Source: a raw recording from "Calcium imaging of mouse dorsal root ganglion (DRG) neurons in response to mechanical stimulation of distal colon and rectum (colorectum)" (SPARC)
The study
The authors image dorsal root ganglia (DRGs) ex vivo, still connected to the mouse colorectum, while applying distension, mucosal shear and chemicals to the gut, to characterise colorectal sensory neurons and map their locations.

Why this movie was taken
It is one of many recordings surveying ganglia at different spinal levels; it was not chosen for what it shows. T13 ganglion, female mouse, 19.7 weeks, zymosan group. VGLUT2 sensory neurons express GCaMP6f (brighter when calcium rises); only a small share of a ganglion's neurons serve the colon. The stimulus, read from the file name, is probably graded distension (steps from 15 to 60 mmHg); onset times are not recorded. Top: widefield fluorescence as deposited, reduced in size. Bottom: same field, aligned, each spot's rise over its baseline relative to its surroundings (black none, white 4%), lightly smoothed in space and time. It hides field-wide changes; focus shifts, movement or debris can light it up, and rings or crescents are probably dust. 175 frames, one in 12 of 2100, about 35 s (timed from this mouse's other recordings); brief events can be missed. Scale unknown.

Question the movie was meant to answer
Do any neurons in this ganglion change calcium during the recording, and if so, which, when and for how long?

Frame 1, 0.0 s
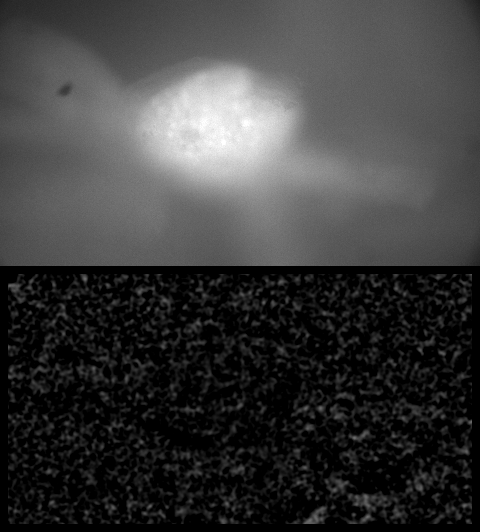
The T13 dorsal root ganglion is the bright oval mass, packed with cell bodies of sensory neurons, and the paler bands running from it are probably its root and nerve. Each neuron is pseudounipolar, with one axon branch reaching a peripheral target and the other the spinal cord. At this level a small minority are expected to serve the colon, mostly through the splanchnic pathway; the rest supply skin, muscle and other organs. In colonic afferents generally, stretch opens mechanosensitive channels in the gut wall, and the resulting spikes can invade the soma, where voltage-gated channels admit calcium that GCaMP6f reports. Graded distension, if that is the stimulus, would test which neurons respond and at what threshold. Zymosan, known from other studies to sensitise colonic afferents, might lower those thresholds.

The ganglion appears to be at rest. Some somata stand out as brighter spots, but this static brightness reflects differences in expression, resting calcium and depth, so it does not identify active cells. In the map of rises above baseline, no soma-sized spot stands out within the ganglion; the weak speckle there is no stronger than in the tissue outside, as expected of noise. Modest spontaneous activity, or a change shared by the whole ganglion, could still go undetected.

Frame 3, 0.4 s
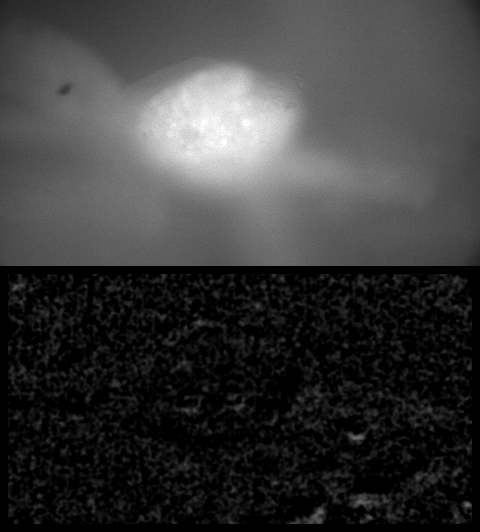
The ganglion's neurons remain quiet over these 0.4 s, with no soma lighting up as a filled, cell-sized spot in the map. The ganglion itself does not move. A few faint, thin arcs lie among the cell bodies, all bowed the same way. They are not cell edges: they follow one side of round dust shadows of equal size that also lie outside the ganglion, and that recur at the same places when this ganglion is recorded at another depth.

The clearest signal, a small crescent over the pale band that is probably nerve or root, is the edge of another such shadow. That band should contain axons rather than somata, and nothing here reports axonal activity.

The interval is long enough for GCaMP6f to begin reporting a strong burst, since in other neurons it rises within tens to hundreds of milliseconds. The lack of a response therefore fits a period without effective drive, though sparse spiking could stay below detection.

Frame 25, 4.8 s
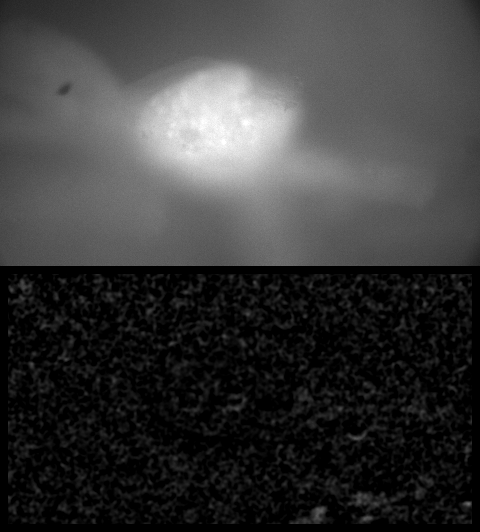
The ganglion's neurons stay quiet for another 4.4 s, with no soma brightening into a filled, cell-sized spot. The tissue also keeps still: the ganglion holds its orientation to within about 0.1 degree until 4.6 s and only begins to turn at 4.8 s. That stillness suggests the gut is not yet being stretched, since the organ is tied to the ganglion through its nerves.

The faint arcs among the cell bodies and the crescent over the probable nerve or root stay in place and weaken by 4.8 s, as edges of dust shadows would when the tissue starts to shift beneath them. They give no sign of calcium decline in a cell or of conducted axonal activity. A small spot that appeared on this band near the ganglion at 3.4 s was gone by 4.0 s and is too isolated to count as a response.

Sustained firing would be expected to build somatic GCaMP6f signal over seconds. Its absence fits a resting baseline, with few neurons here likely to serve the colon.

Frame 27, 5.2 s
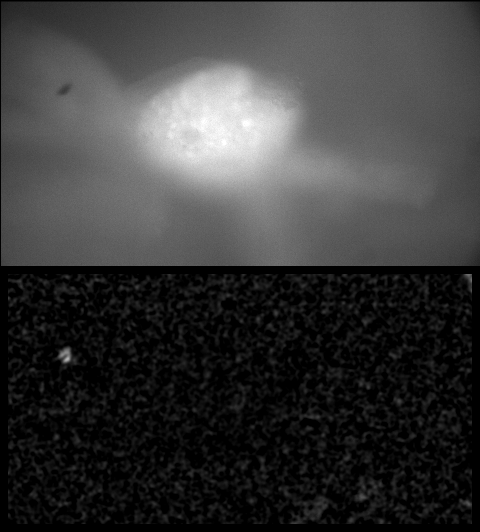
The ganglion's neurons still show no calcium response, but the tissue is now being moved. Between about 4.8 and 5.4 s the ganglion and its surroundings turn together by roughly 0.4 degree and shift in the field, while no soma fills with signal.

This may be the first distension step reaching the ganglion through its attached nerves. In earlier work from such a preparation, the colorectum is distended at 15, 30, 45 and 60 mmHg in 5 s steps (PMC6513768). Bath flow or handling could also move the tissue, and no pressure trace is available to decide.

The one clear new signal, growing from 5.0 to 5.2 s, lies over a dark speck beside the ganglion and is split by a dark line. A firing neuron would brighten across its soma; the speck turns with the tissue, so it is probably debris or pigment on it that lights up because it has shifted. The arcs among the cell bodies and the crescent fade over the same interval, as dust-shadow edges should when the tissue beneath them moves.

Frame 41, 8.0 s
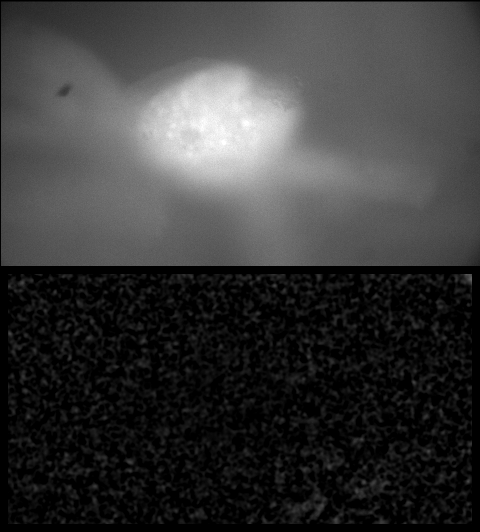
The ganglion's neurons remain without a detectable calcium response through 8.0 s, while the tissue is held in the position it took at about 5.2 s. The orientation reached then stays constant to within a few hundredths of a degree for nearly 3 s. A quick move followed by a steady hold fits the plateau of a distension step better than bath flow or irregular contraction, which would be expected to fluctuate.

No soma fills with signal in the map, and the bright cell bodies keep the same pattern. Three seconds is long enough for sustained firing to build GCaMP6f signal. If this is the lowest pressure step, low-threshold stretch afferents should be firing (PMC6513768), so none seems to be driven strongly among the cells in focus.

The signal at the dark speck is gone by 5.6 s and returns weakly at 6.6 to 7.0 s without any change in the tissue's orientation, so it reflects only tiny residual shifts. Faint, diffuse patches beyond the probable nerve or root are broader than somata and lie outside the ganglion, so they are unlikely to be neuronal.

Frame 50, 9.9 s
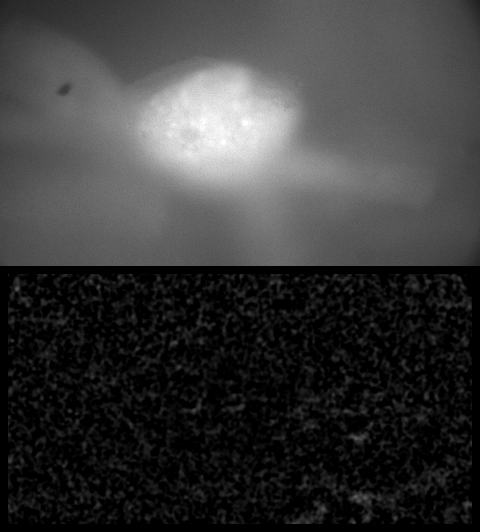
The ganglion's neurons still give no calcium response I can identify, and the tissue is now let go. It stays in its held position until about 9.5 s, then turns back by about 0.3 degree by 9.9 s, close to its starting orientation. The hold lasted about 4.4 s, close to the 5 s distension steps used in this kind of preparation (PMC6513768), so a pressure step applied and released is now the likeliest cause.

Other recordings of this ganglion support that. In a second probable distension run the tissue also turns and holds for about 5 s; with flow along the gut lining it rocks about every 1.2 s instead. The ganglion's movement therefore seems to follow what is done to the gut.

The dark speck lights up at 8.9 to 9.3 s and is dark again by 9.7 s. The arcs among the cell bodies and the crescent on the probable nerve or root then return, as expected if the tissue has gone back under the same dust shadows. No soma brightened during the hold or at its release, so colonic afferents show no detectable recruitment at this step.

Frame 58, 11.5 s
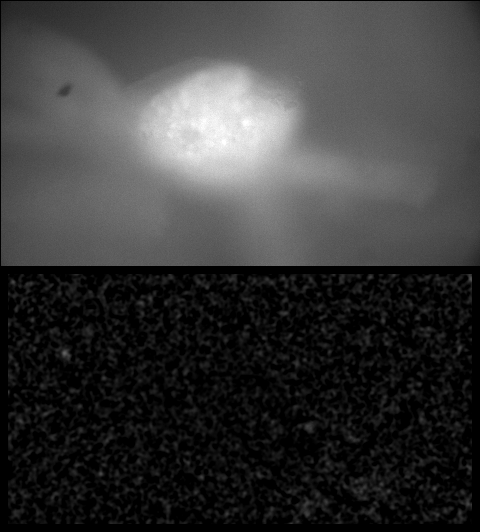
The ganglion's neurons still show no calcium response as the tissue is moved a second time. It rests near its starting orientation until 11.1 s, then turns by about 0.4 degree by 11.5 s, in the same direction as at 5 s and by at least as much. If the first hold was a distension step, this is probably the next, after a pause of about 1.5 s.

Stretch-sensitive colonic endings that adapt quickly should fire most at such an onset, yet no soma fills with signal by 11.5 s. The time is short, so a slow or weak response could still build.

The arcs among the cell bodies and the crescent on the probable nerve or root persist to 10.9 s and fade as the tissue moves, while the dark speck lights up. The speck turns with the tissue and the ganglion, so it is not on the optics, whereas the arcs mark dust shadows that are. A faint spot on the nerve or root beside the ganglion at 11.5 s is too weak and brief to call a response.

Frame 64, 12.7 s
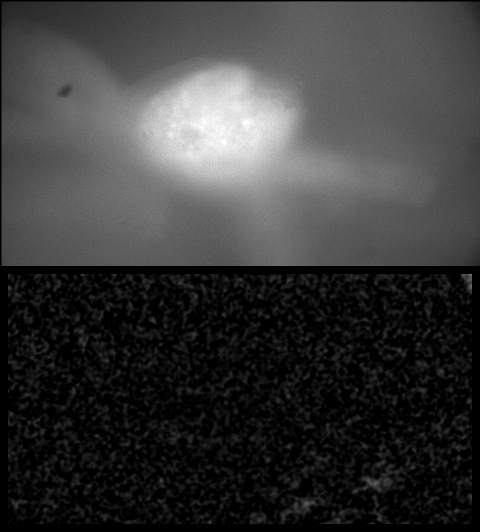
The ganglion's neurons still show no calcium response through 12.7 s, while the tissue is held in its second displaced position. The orientation stays steady from 11.5 s, as it would on the plateau of a pressure step, and no soma fills with signal in that time. The second step in the published protocol is 30 mmHg, which should also drive high-threshold stretch afferents (PMC6513768), but identifying this hold with that pressure is a guess.

The faint spot on the probable nerve or root beside the ganglion lasts to 11.7 s and is gone by 11.9 s, too brief and weak to suggest firing in an attached cell.

The diffuse patches beyond this band strengthen by 11.7 s and persist, while the arcs and crescent stay absent. A turned tissue crosses fixed shading and dust differently at different places, so these features need not rise and fall together. The dark speck lights up at 12.3 s and the field's shaded corner brightens on and off, which fits tiny residual shifts rather than activity.

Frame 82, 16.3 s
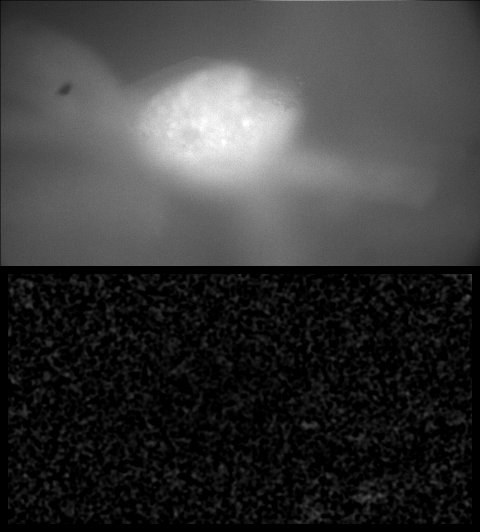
The ganglion's neurons still show no calcium response through 16.3 s, although the tissue stays displaced until about 16.1 s and then starts to return. This second hold lasts about 4.8 s, again close to the 5 s expected of a distension step. No soma brightens during it, and at 16.3 s, as the tissue turns back, the faint short streak in the ganglion barely exceeds the speckle.

Slowly adapting colonic afferents would be expected to keep firing through the plateau and raise calcium in a whole soma. Their silence suggests that few or none of the cells in focus are stretch-sensitive colonic afferents, provided the movement does report distension.

The dark speck lights up near 13.1 and 15.7 s with no turn of the tissue, so small residual shifts are enough. The diffuse patches beyond the probable nerve or root persist to 15.7 s and weaken as the position changes, which fits displacement. A faint spot on this band near the ganglion appears at 13.9 s and again at 16.3 s, too weak and intermittent to establish firing.

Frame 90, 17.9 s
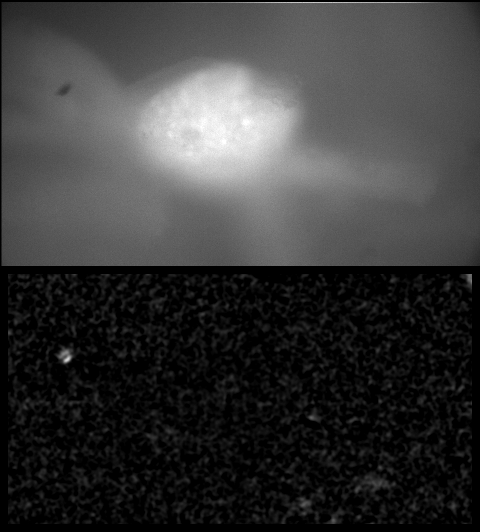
The ganglion's neurons still show no calcium response through 17.9 s, as the tissue is released and then moved a third time. It rests near its starting orientation from 16.5 to about 17.5 s, then turns by about half a degree by 17.9 s. The onsets so far, near 5.1, 11.3 and 17.7 s, are about 6.3 s apart, with two holds of 4 to 5 s between them. Timing this regular points to a programmed stimulus, probably graded distension, more than to spontaneous gut contraction or handling.

No soma fills with signal on release or at the new onset. The crescent on the probable nerve or root returns at 16.5 s, opens into part of a ring by 16.9 s and fades by 17.3 s. A partial ring is what a round dust shadow gives when the tissue behind it moves, and it is not axonal calcium.

The spot on this band near the ganglion fades after 16.5 s and reappears at 17.9 s with a different shape and position, unlike a stationary firing soma. The dark speck lights up as the tissue moves.

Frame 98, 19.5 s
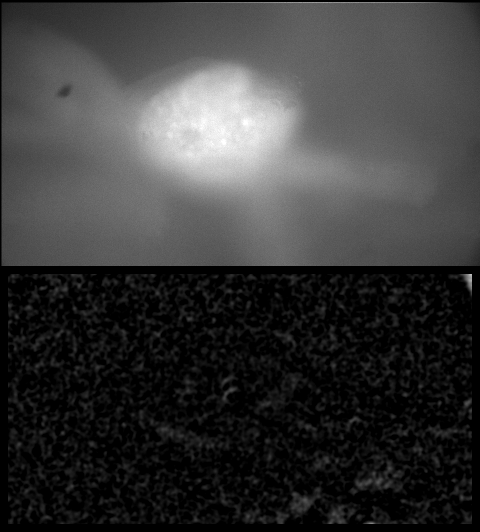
The ganglion's neurons still show no convincing calcium response during the third hold, which displaces the tissue further than the first two. Measured from the preceding rest, the turn is now about 0.5 degree, against about 0.4 before, as a stronger pull from a higher distension pressure would give. A third step in the published series would be 45 mmHg, but the pressure is not recorded here.

Arcs appear among the cell bodies at 18.1 s and sharpen to a double crescent by 19.3 to 19.5 s without filling a soma. They are the edges of overlapping round dust shadows, clearer now because the tissue has moved further beneath them. The somata keep their sharpness, so no focus change is needed. A weak response in a cell lying under those edges cannot be excluded.

Faint bands along the ganglion's margin and broader patches beyond the probable nerve or root strengthen with the same displacement. The dark speck fades by 18.5 s, lights up again at 18.7 to 18.9 s and is gone by 19.5 s.

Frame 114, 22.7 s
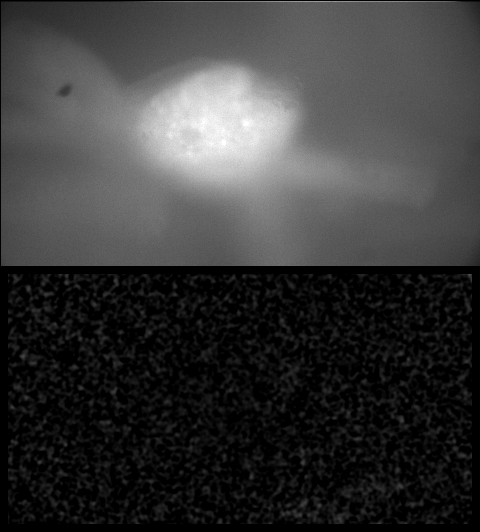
The ganglion's neurons still show no convincing calcium response through the rest of the third hold or its release. The tissue stays turned until about 22.5 s and swings most of the way back by 22.7 s, after a hold of about 4.9 s. Three holds of 4 to 5 s at regular intervals now strongly suggest stepped gut distension pulling on the ganglion through its nerves.

The arcs among the cell bodies and the band along the ganglion's margin persist to 22.1 s and are gone by 22.7 s, along with almost all of the patches beyond the probable nerve or root. So fast a loss, shared by somatic and non-somatic regions, cannot be GCaMP6f decay in separate large sensory neurons. No filled soma is left fading after it, which makes a response hidden beneath the arcs less likely.

The dark speck lights up at 20.1 to 20.5 s and again at 22.1 s while the orientation holds, so tiny shifts continue. Release of stretch evokes no detectable firing either.

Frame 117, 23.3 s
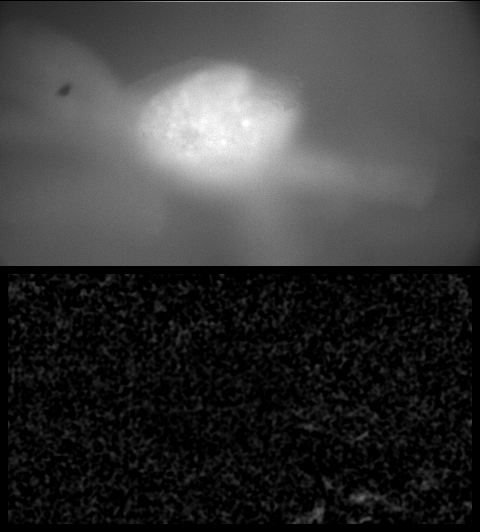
The ganglion's neurons remain quiet through 23.3 s, with no soma filling with signal and no return of the arcs among the cell bodies. The tissue completes its return by about 23.1 s and then stays at its resting orientation, as after the two earlier holds. This pause between movements again fits a stepped stimulus.

Patches beyond the probable nerve or root reappear by 22.9 s and persist, with faint short streaks on the band itself. The same patches were present in the rest before the first movement, so they belong to this resting position over fixed shading and dust rather than to a new event. Broad, irregular patches outside the ganglion do not look like sensory somata.

The dark speck lights up only at 23.1 s as the tissue settles. A neuron driven by the preceding stretch should still hold raised calcium for a second or so after firing stops, and none does. Colonic afferents in focus therefore appear unrecruited by the third hold.

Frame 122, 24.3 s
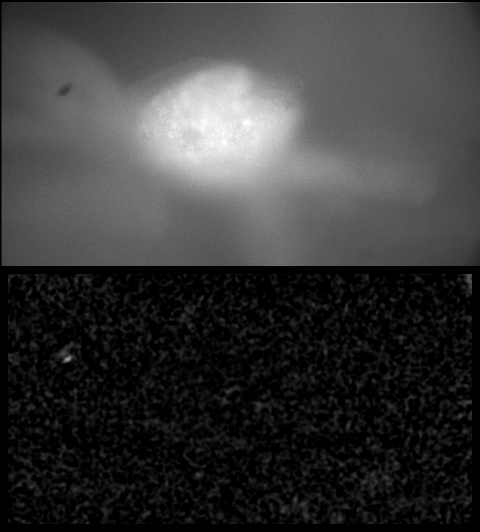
The ganglion's neurons still show no calcium response through 24.3 s, when the tissue starts to move for a fourth time. It keeps its resting orientation to 24.1 s and has turned by about 0.4 degree at 24.3 s, some 6.5 s after the third onset. The published distension series has four steps, the last at 60 mmHg (PMC6513768), so this may be the strongest stimulus of the run.

No soma fills with signal. One faint arc among the cell bodies at 24.3 s is the edge of a dust shadow beginning to show as the tissue shifts beneath it.

The brief changes on the probable nerve or root are also better explained by movement than by axonal firing. A thin streak beside the ganglion strengthens at 23.5 s and weakens by 23.7 s, while the crescent farther along fades by 24.1 s. At this frame rate conducted spikes would not be seen travelling anyway. Between 24.1 and 24.3 s the patches beyond this band nearly vanish and the dark speck lights up, as at earlier onsets.

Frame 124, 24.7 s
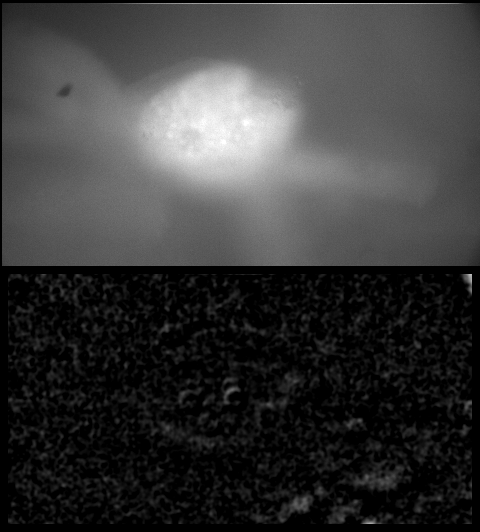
The ganglion's neurons still show no convincing calcium response as the fourth and largest movement is completed. By 24.7 s the tissue has turned by about 0.6 degree from rest, compared with about 0.4, 0.4 and 0.5 degree before. Four movements of growing size are what graded distension would produce if a fuller gut pulls harder on the nerves, although no pressure was recorded.

By 24.5 s the arcs return among the cell bodies, with a faint band along the ganglion's margin, and all persist at 24.7 s. Several neurons recruited together could brighten this quickly, but each should fill its soma. These arcs bow the same way because each is one edge of a round dust shadow, and patches outside the ganglion strengthen with them. They are stronger than in the third hold because the tissue has moved further.

The dark speck's signal overlaps the arcs at 24.5 s, then disappears. A weak response beneath the arcs cannot be excluded, but the somata clear of them show no rise at this onset, when stretch-sensitive afferents should respond most.

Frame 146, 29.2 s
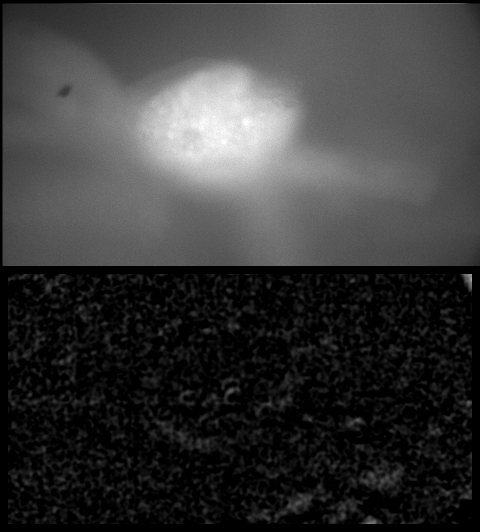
The ganglion's neurons still show no convincing calcium response while the tissue is held in its most displaced position. Its orientation stays constant to within a few hundredths of a degree from 24.9 to 29.2 s, as expected of a pressure plateau, and focus changes very little. If this is the top distension step, it is the strongest test of colonic afferents in this recording.

Slowly adapting and high-threshold afferents should hold somatic calcium raised for seconds here, and steady firing should fill the soma. Away from the arcs nothing does: a sustained local brightening of about 2% would stand clear of the background, and none appears. The arcs keep their shape and place as dust shadows over a still tissue would.

A patch on the margin near the nerve or root strengthens around 27.0 to 28.4 s; it follows the ganglion's edge, so movement explains it better than a cell. The tissue itself has not begun to return by 29.2 s. The likeliest reading is that few or no distension-sensitive colonic neurons lie in focus.

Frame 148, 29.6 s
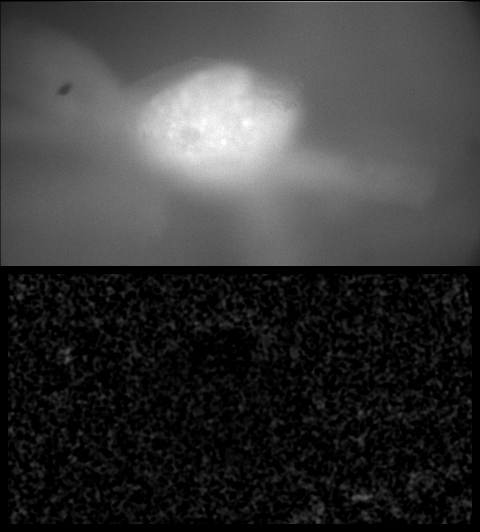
The ganglion's neurons still show no calcium response as the tissue is let go from its fourth hold. It swings most of the way back between 29.2 and 29.4 s, after about 4.9 s, and is at its resting orientation by 29.6 s. The fast onset, steady hold and fast release repeat what happened three times before, which fits distension pressure being switched on and off at the gut.

By 29.4 s the arcs among the cell bodies, the margin bands and the crescent on the probable nerve or root are gone, and the patches beyond it have almost vanished. The dark speck, which rides with the tissue, lights up weakly.

Calcium in separate large somata would be unlikely to clear this fast and all at once. A response hidden beneath the arcs should also have left a fading, filled soma once the tissue returned, and none is visible. That makes a hidden response to the largest step unlikely.

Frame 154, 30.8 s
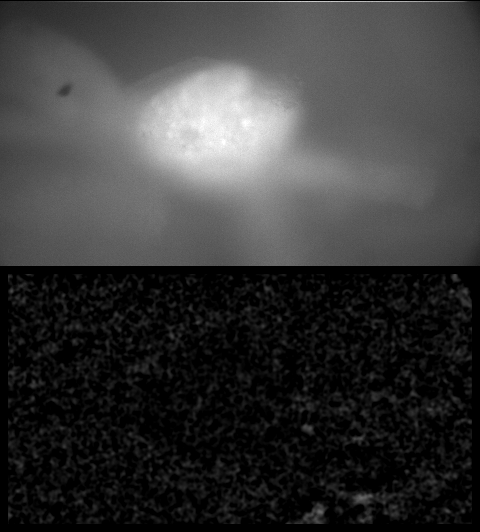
The ganglion's neurons stay quiet for 1.2 s after the fourth release. No soma fills with signal, and the arcs among the cell bodies do not return. Calcium raised during the hold would probably still be declining over this interval, so the lack of any filled, fading soma further weakens the idea of a response hidden beneath the arcs. There is no sign of after-discharge, which sensitised colonic afferents might show once stretch ends.

The tissue keeps its resting orientation, with only tiny shifts: the dark speck lights up at 30.4 s and is nearly gone by 30.6 s, and the shaded corner then brightens. The spot on the probable nerve or root beside the ganglion shows faintly at 30.0 s and again at 30.8 s but not between, too intermittent for sustained calcium in an attached cell.

The patches beyond this band strengthen gradually, as they do when the tissue is at rest over the fixed shading. No colonic afferent recruitment is evident.

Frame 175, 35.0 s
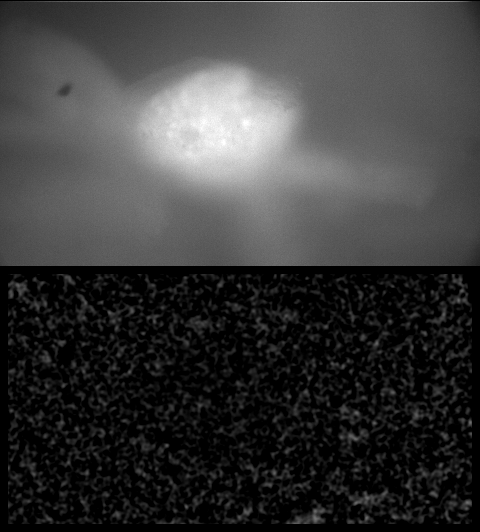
The ganglion's neurons stay quiet to the end of the recording: over these last 4.2 s no soma fills with signal, and the arcs among the cell bodies stay absent. The tissue stays at rest, with no fifth movement, as expected if the series had four steps. The stronger speckle at 35.0 s is equal inside and outside the ganglion, so it is probably noise from having fewer frames to smooth at the end.

The crescent on the probable nerve or root reappears and varies in place, the dark speck lights up faintly at 33.0 s, and the spot beside the ganglion fades by 31.4 s, leaving only a brief streak there at 33.6 s. None behaves like a cell.

Across the 35 s no neuron shows a convincing calcium response to any of the four probable distension steps. The ganglion as a whole does not brighten either: its fluorescence declines slowly by about 1%, as its surroundings do, which fits bleaching or lamp drift. Colonic afferents were perhaps absent from this focal plane, below threshold or firing too sparsely to detect. Brief events between sampled frames remain untested, as does any effect of zymosan.

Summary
In this T13 ganglion, sensory neurons carry signals from skin, muscle and viscera, a few probably from the colon. In colonic afferents generally, gut stretch triggers spikes that can invade the soma, admit calcium and brighten GCaMP6f. Here the somata stayed quiet: from 0.0 to 35.0 s none filled with a convincing rise above baseline, and the pattern of brighter and dimmer cells persisted.

The tissue, however, moved four times in a regular series. It turned quickly, was held and was released at about 5.1 to 9.6, 11.3 to 16.2, 17.7 to 22.6 and 24.2 to 29.3 s. The turns grew from about 0.4 to 0.6 degree. This matches the 5 s distension steps of 15, 30, 45 and 60 mmHg used in such a preparation (PMC6513768). A second probable distension recording of this ganglion shows four such growing holds, whereas flow along the gut lining makes it rock about every 1.2 s. The gut was therefore probably distended, pulling the ganglion through its nerves. The thin arcs that appear among the somata are edges of dust shadows crossed by the moving tissue.

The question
No neuron shows a convincing calcium change, so there is no cell, onset or duration to report. This holds during all four probable steps and after each release. Sustained local rises of about 2% would have been seen in somata in focus and clear of the dust; none appears. The same analysis finds a filled, soma-sized transient of about 2% in another recording of this ganglion at a different depth, lasting a few seconds before its first step. The ganglion as a whole does not brighten with the steps either. Weak, brief, deep or dust-covered responses remain untested. The step times are inferred from movement, not from a pressure record.

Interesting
1. The ganglion's movement probably records the stimulus. Four holds of 4 to 5 s, with onsets about 6.3 s apart and growing in size, give the missing distension times. Confidence is high for the movement and its timing, moderate to high for distension as its cause, and low for the exact pressures. A synchronised pressure trace, or a repeat with the nerve cut, would test this.

2. No afferent in focus responds to any probable step, even in a zymosan-group mouse. Colonic cells are sparse: even in the L6 ganglion, where mouse colorectal neurons are concentrated among lumbosacral ganglia, they are fewer than 10% (PMC6513768). Removing T13-L1 ganglia does not abolish pain responses to rectal distension, whereas removing L5-S1 does (PMC9475039). Few T13 cells at this depth may therefore be distension-sensitive. Confidence in the quiet is fairly high, in its meaning low. Imaging all depths, with colonic tracing, a positive stimulus to confirm viability and vehicle controls, would test this.

3. A rounded dim area persists among the bright somata. A dust shadow overlaps it, but most of the dimness stays with the tissue when the dust shifts and recurs in another recording at a different depth, so it is largely real. It could be neurons with low GCaMP6f or little VGLUT2, low resting calcium, a vessel, or cells lying deeper; its identity is a guess. Confocal imaging, a saturating calcium load and neuronal, VGLUT2 and vessel staining could distinguish these.

